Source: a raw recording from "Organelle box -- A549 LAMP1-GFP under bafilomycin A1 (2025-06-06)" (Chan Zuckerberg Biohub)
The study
Live, uninfected A549 human lung adenocarcinoma cells, endogenously GFP-tagged at LAMP1, were given bafilomycin A1 (5 or 50 nM), which blocks lysosomal acidification, or the vehicle DMSO, and imaged four times from about 3 h or 20 h after treatment. Nine fields were filmed per condition.

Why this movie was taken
It is one field of the 50 nM, 3 h condition, in a collection comparing dose and treatment time; it was not chosen for what it shows. Top left: LAMP1-GFP (lysosome marker). Top right: brightfield, one plane. Bottom left: nuclear stain. Bottom right: merge, GFP green and nuclei magenta. Only 4 frames, at 3, 4.65, 5.65 and 6.65 h after treatment, so there is no pre-treatment frame and cells can move, divide or detach unseen between frames. Spinning-disk confocal, 0.349 µm per pixel. GFP is a maximum projection that may not span the whole cell depth. Fluorescence is shown at fixed contrast with gamma 0.7, and the brightest parts can saturate. Bleaching, drift and focus are uncorrected. Fields of one well may overlap and are not independent replicates.

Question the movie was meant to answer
Do the brightness, size, number or position of LAMP1-GFP structures, or the cells and nuclei themselves, change between 3 and 6.65 h in 50 nM bafilomycin A1, and if so how?

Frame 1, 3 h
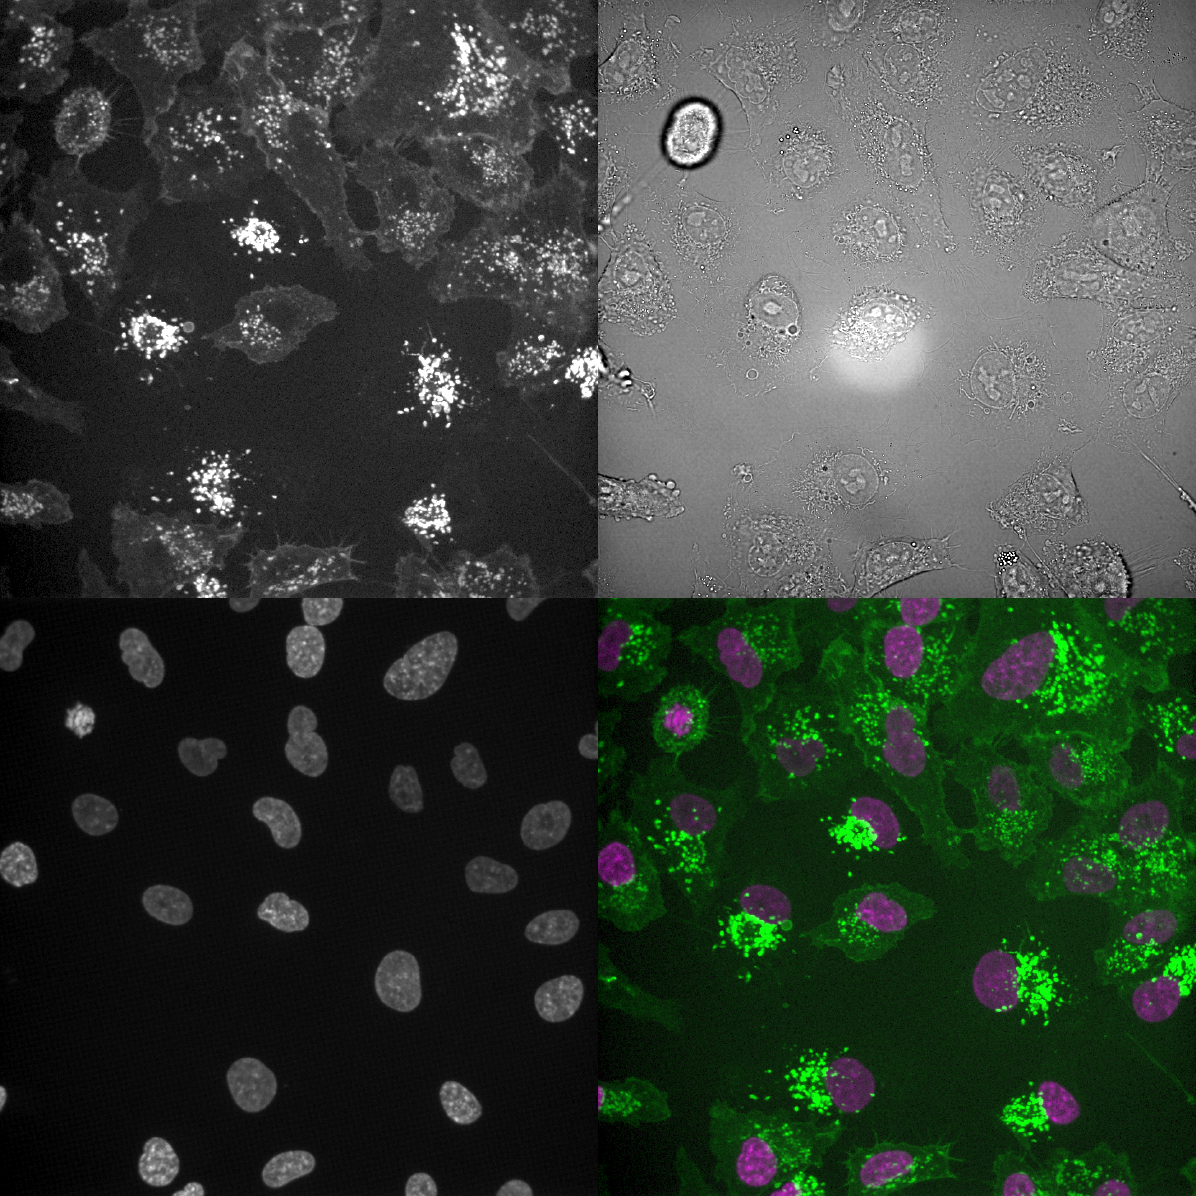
LAMP1 is a heavily glycosylated membrane protein of late endosomes and lysosomes, so its GFP tag reports where these compartments lie. Normally the V-ATPase pumps protons into them, activating the hydrolases that digest endocytic and autophagic cargo, while microtubule motors move them between the cell centre and periphery. Bafilomycin A1 blocks that pump. In other cells this stalls degradation and can enlarge or reposition lysosomes; the experiment asks whether that happens here.

After 3 h at 50 nM, the lysosomes remain discrete puncta, mostly gathered beside the nucleus, but the cells differ sharply. Some pack very bright lysosomes into a juxtanuclear cluster and show almost no LAMP1 at the surface; others have dimmer, scattered puncta plus LAMP1 outlining the plasma membrane and filopodia. This could reflect differences in tagged-allele expression or LAMP1 trafficking, and without an untreated frame it cannot be assigned to the drug. The brightest clusters may also saturate, hiding single-lysosome sizes.

Most cells are spread, with smooth interphase nuclei, some of them lobed. One rounded cell has compact, irregular chromatin and fine fibres anchoring it, probably early mitosis, with lysosomes spread around the chromosomes. Brightfield shows vacuoles in a few cells, but no widespread vacuolation or death.

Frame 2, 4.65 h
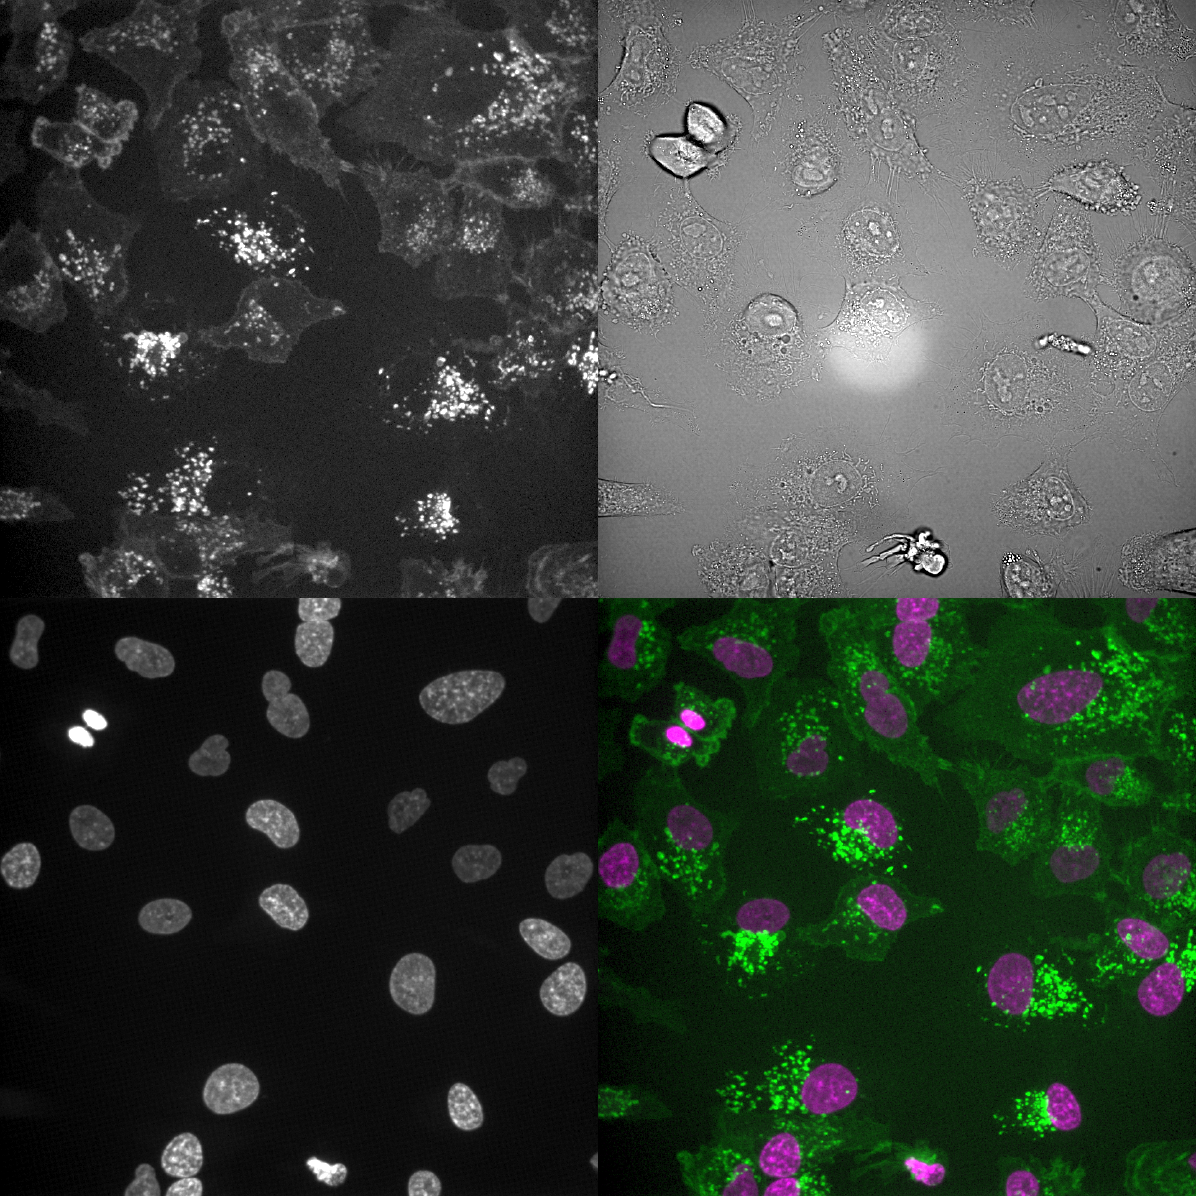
The mitotic cell has completed chromosome segregation, confirming the earlier reading: two compact, bright chromatin masses now lie in adjoining daughters, each with LAMP1 puncta and LAMP1 at its surface. So 50 nM bafilomycin has not prevented this late mitosis, or the sharing of lysosomes between daughters.

A cell at the bottom edge, probably the one that was spread with an elongated interphase nucleus, has contracted into a lobed, blebbing body with retraction fibres and clumped chromatin; its nucleus has shrunk from about 165 to 70 µm². This is probably apoptosis, although abnormal mitotic entry is possible; one cell does not establish drug toxicity.

Lysosomes have moved differently in neighbouring cells. Two bright juxtanuclear clusters have clearly loosened, their root-mean-square radius growing from about 7 to 10 µm and from 9 to 11 µm, and a third has spread slightly; another has tightened and one has not changed. Outward transport or cell spreading could explain the loosening. LAMP1 also looks dimmer, but a DMSO field dims about as much over the same interval, so LAMP1 loss in response to the drug cannot be inferred. A few ring-like LAMP1 vesicles are visible, one apparently persisting from 3 h, without widespread lysosomal swelling.

Several interphase nuclei have taken up more DNA stain without changing size. This also happens in DMSO, so it probably reports dye loading rather than chromatin compaction.

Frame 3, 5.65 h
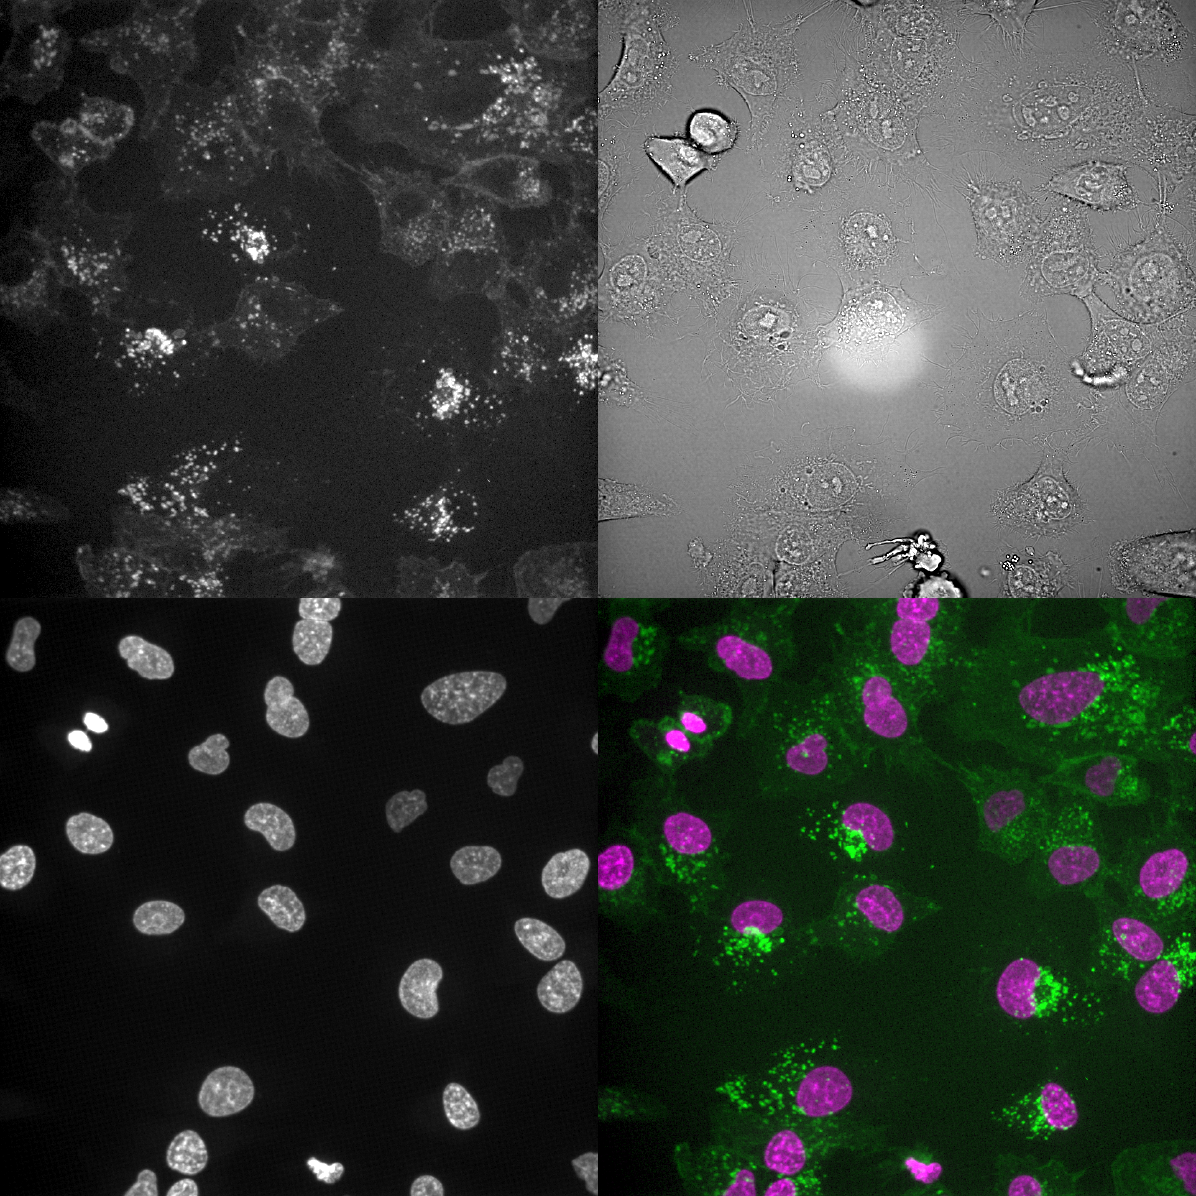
Some cells are drawing their lysosomes inward, while others are not. In two bright cells the loosened LAMP1 cluster has condensed against the nucleus by about a fifth in radius, and a third, already compact, has tightened slightly. In the clearest case a smooth oval nucleus, already flattened beside its lysosomes, has become kidney-shaped around a dense, partly ring-like cluster. Dynein probably carries these lysosomes toward the centrosome, and the centrosomal microtubules or the crowded organelles may dent the nucleus. Another cell's compact cluster has loosened over the same hour, and one cluster that had loosened has spread further, so neither dispersal nor gathering is a shared drug response.

LAMP1 looks dimmer at the surface as well as on puncta, much as in a DMSO field over the same interval, so bleaching or focus is a more likely cause than drug-induced protein loss. Widespread lysosomal swelling is still absent.

Many interphase nuclei have brightened abruptly, some about threefold, without shrinking. DMSO nuclei do so too, so this is probably dye uptake that differs from cell to cell. In other work A549 cultures contain a subpopulation that excludes the DNA dye Hoechst and expresses more of the ABCG2 pump (PMC2234429), which could make uptake uneven.

The daughter nuclei remain small and compact, so chromatin decondensation has made little visible progress. The blebbing cell keeps its clumped chromatin without forming a mitotic figure, favouring apoptosis. A rounded cell has appeared against it at the field edge; with its nucleus out of view, mitosis and death cannot be told apart.

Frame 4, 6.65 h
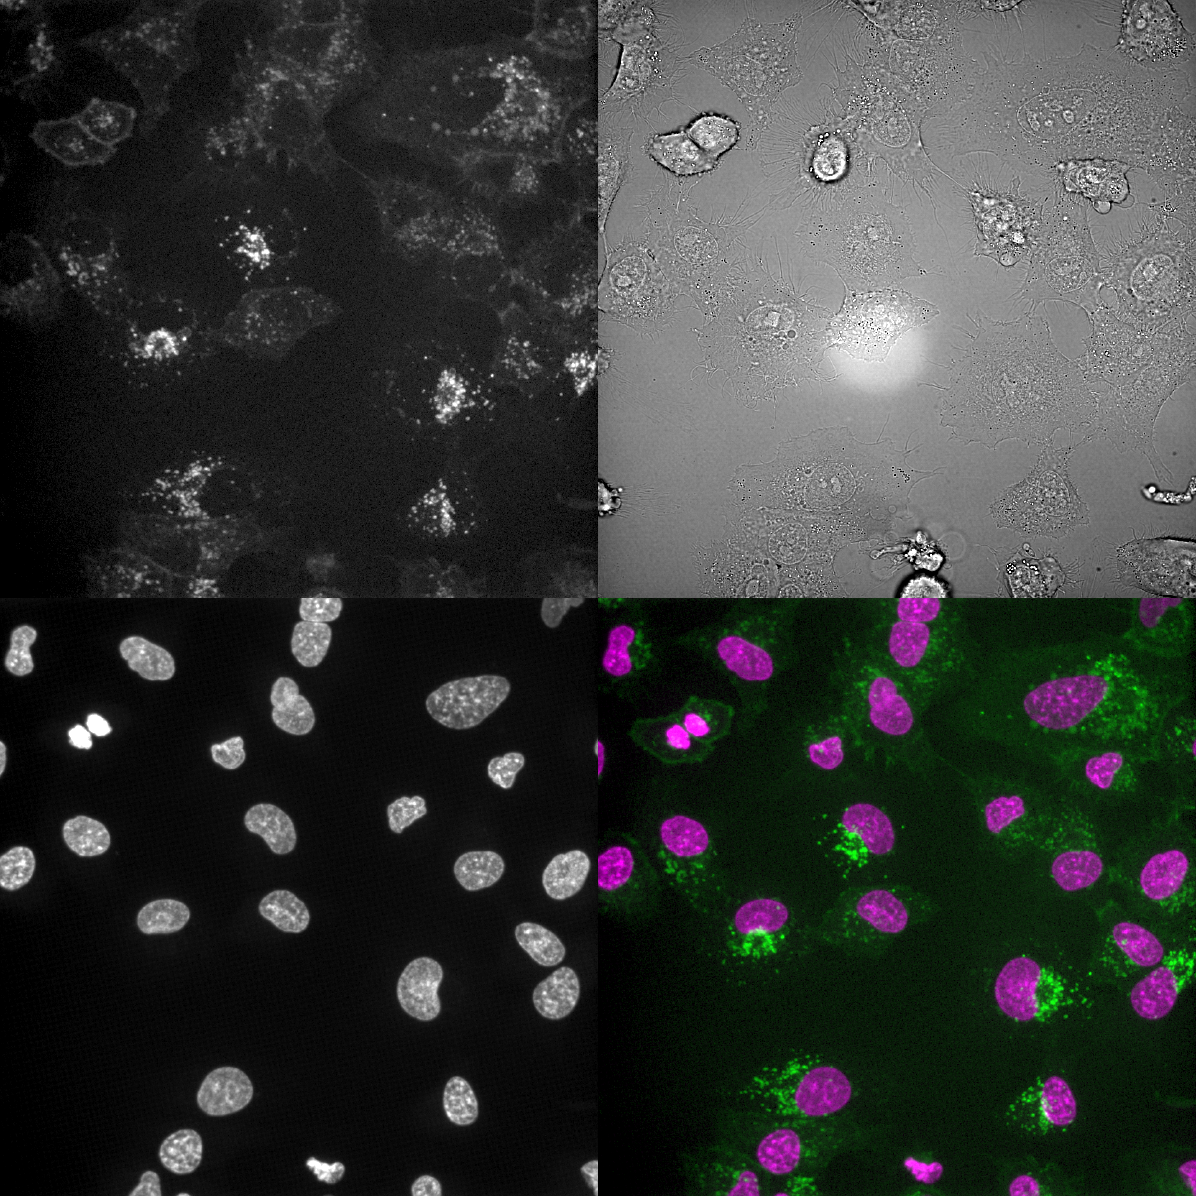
Three more cells have begun to contract, and probably to die. Each had a lobed or notched nucleus at 5.65 h; now that nucleus is more angular and 10 to 35% smaller in area. One cell has rounded up among fine retraction fibres and the other two are blebbing. Shrinkage and blebbing without a mitotic figure fit early apoptosis, in which caspase-activated actomyosin contraction drives blebbing, though caspases are not reported here. Their nuclei also brighten up to about 3.5-fold, far more than shrinkage could produce, and only to the level of their spread neighbours. So they have mostly taken up stain late, perhaps as dye pumps or the membrane failed, and the brightness does not show condensed chromatin.

The first dying cell now carries pale, ballooning blebs, suggesting a failing membrane. Delayed bafilomycin toxicity is plausible: two other 50 nM fields show similar late contractions, whereas a matched 3 h DMSO field shows little. But in a field given DMSO for 20 h most cells round up during its own imaging session, so imaging or dye stress can do this without the drug.

The bright-LAMP1 cells remain spread, their lysosomes still discrete and juxtanuclear; one scattered population has drawn closer to its nucleus, its radius falling from about 12 to 9 µm. LAMP1 dims further almost everywhere, as it does in DMSO, and widespread swelling is still absent.

Both daughters have flattened against each other and their nuclei have enlarged slightly, so mitotic exit is proceeding, but chromatin remains unusually compact two hours after segregation was seen.

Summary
LAMP1 marks late endosomes and lysosomes, which the V-ATPase acidifies and microtubule motors position. Bafilomycin blocks that pump, but no pH or degradation readout confirms this here. At 3 h the cells already differed: some packed very bright lysosomes beside the nucleus with little visible surface LAMP1, while others had dimmer puncta plus LAMP1 along the plasma membrane. By 4.65 h two bright clusters had clearly loosened while another tightened. By 5.65 h one of the loosened clusters had regathered and the other had spread further, regathering by 6.65 h, so lysosome position shifted cell by cell. Puncta stayed discrete, with a few ring-like vesicles but no widespread swelling, as LAMP1 signal dimmed almost everywhere.

One probably mitotic cell at 3 h had segregated its chromosomes by 4.65 h, and its daughters had flattened together by 6.65 h. A cell at the bottom edge was blebbing with clumped chromatin by 4.65 h, and a rounded cell of unknown fate lay against it from 5.65 h. Three more contracted between 5.65 and 6.65 h, their nuclei becoming smaller and angular, probably in early apoptosis. Most cells stayed spread. Interphase nuclei more than doubled in stain brightness at nearly constant size, as in DMSO, so this reflects dye uptake rather than condensation.

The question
Partly. Mean LAMP1 signal falls by about half from 3 to 6.65 h, but it falls similarly (about 45%) in a matched DMSO field, so the loss is mainly bleaching, focus or another shared effect. Lysosomes change position in individual cells, by 2 to 3 µm in cluster radius, without a shared direction. General swelling is not seen: unsaturated puncta keep the same width throughout, and match DMSO, although saturation at 3 h hides single-lysosome sizes in the brightest clusters. Number cannot be judged, because clusters merge and faint puncta drop out. The clearest changes are in cells and nuclei: a division between 3 and 4.65 h, one probable death by 4.65 h and three more by 6.65 h. Two other 50 nM fields of this well also show late contraction and the matched DMSO field shows little, which hints at a drug effect. But most cells in a 20 h DMSO field rounded up during imaging, so the deaths cannot be assigned to bafilomycin. Effects completed before 3 h would be missed.

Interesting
1. Cells may die around the time they finally take up DNA stain. Two of the three late-contracting nuclei were among the dimmest at 5.65 h, then reached the level of surviving nuclei as they shrank; the third was also dimmer than most. Stain brightness at 3 h did not predict death, since equally dim nuclei survived. A549 cultures contain a Hoechst-excluding subpopulation with more ABCG2 (PMC2234429), so energy-starved pumps or a leaking membrane could let dye in. Confidence is low: the dye is not named and there are few deaths. Image every few minutes with an ABCG2 inhibitor, a membrane-integrity dye and a caspase reporter, in DMSO and drug.

2. One nucleus, already flattened beside its lysosomes, became kidney-shaped around the cluster at 5.65 h and stayed so at 6.65 h; another was bean-shaped beside its cluster from 3 h. The shapes are clear; their cause is not. Centrosomal microtubules or crowded organelles could indent the nucleus. Image centrosomes and microtubules, and inhibit dynein or depolymerise microtubules.

3. Daughter chromatin remained compact for at least two hours after segregation was seen, each mass under 50 µm² against roughly 150 to 250 µm² for most interphase nuclei. Mitotic exit may be slowed, by the drug, DNA stain or light; one DNA stain, SiR-DNA, impairs chromosome segregation under imaging light in other cell lines (PMC10509460). With one division the cause is uncertain. Time decondensation and nuclear-envelope import in DMSO and drug, varying stain and light dose.

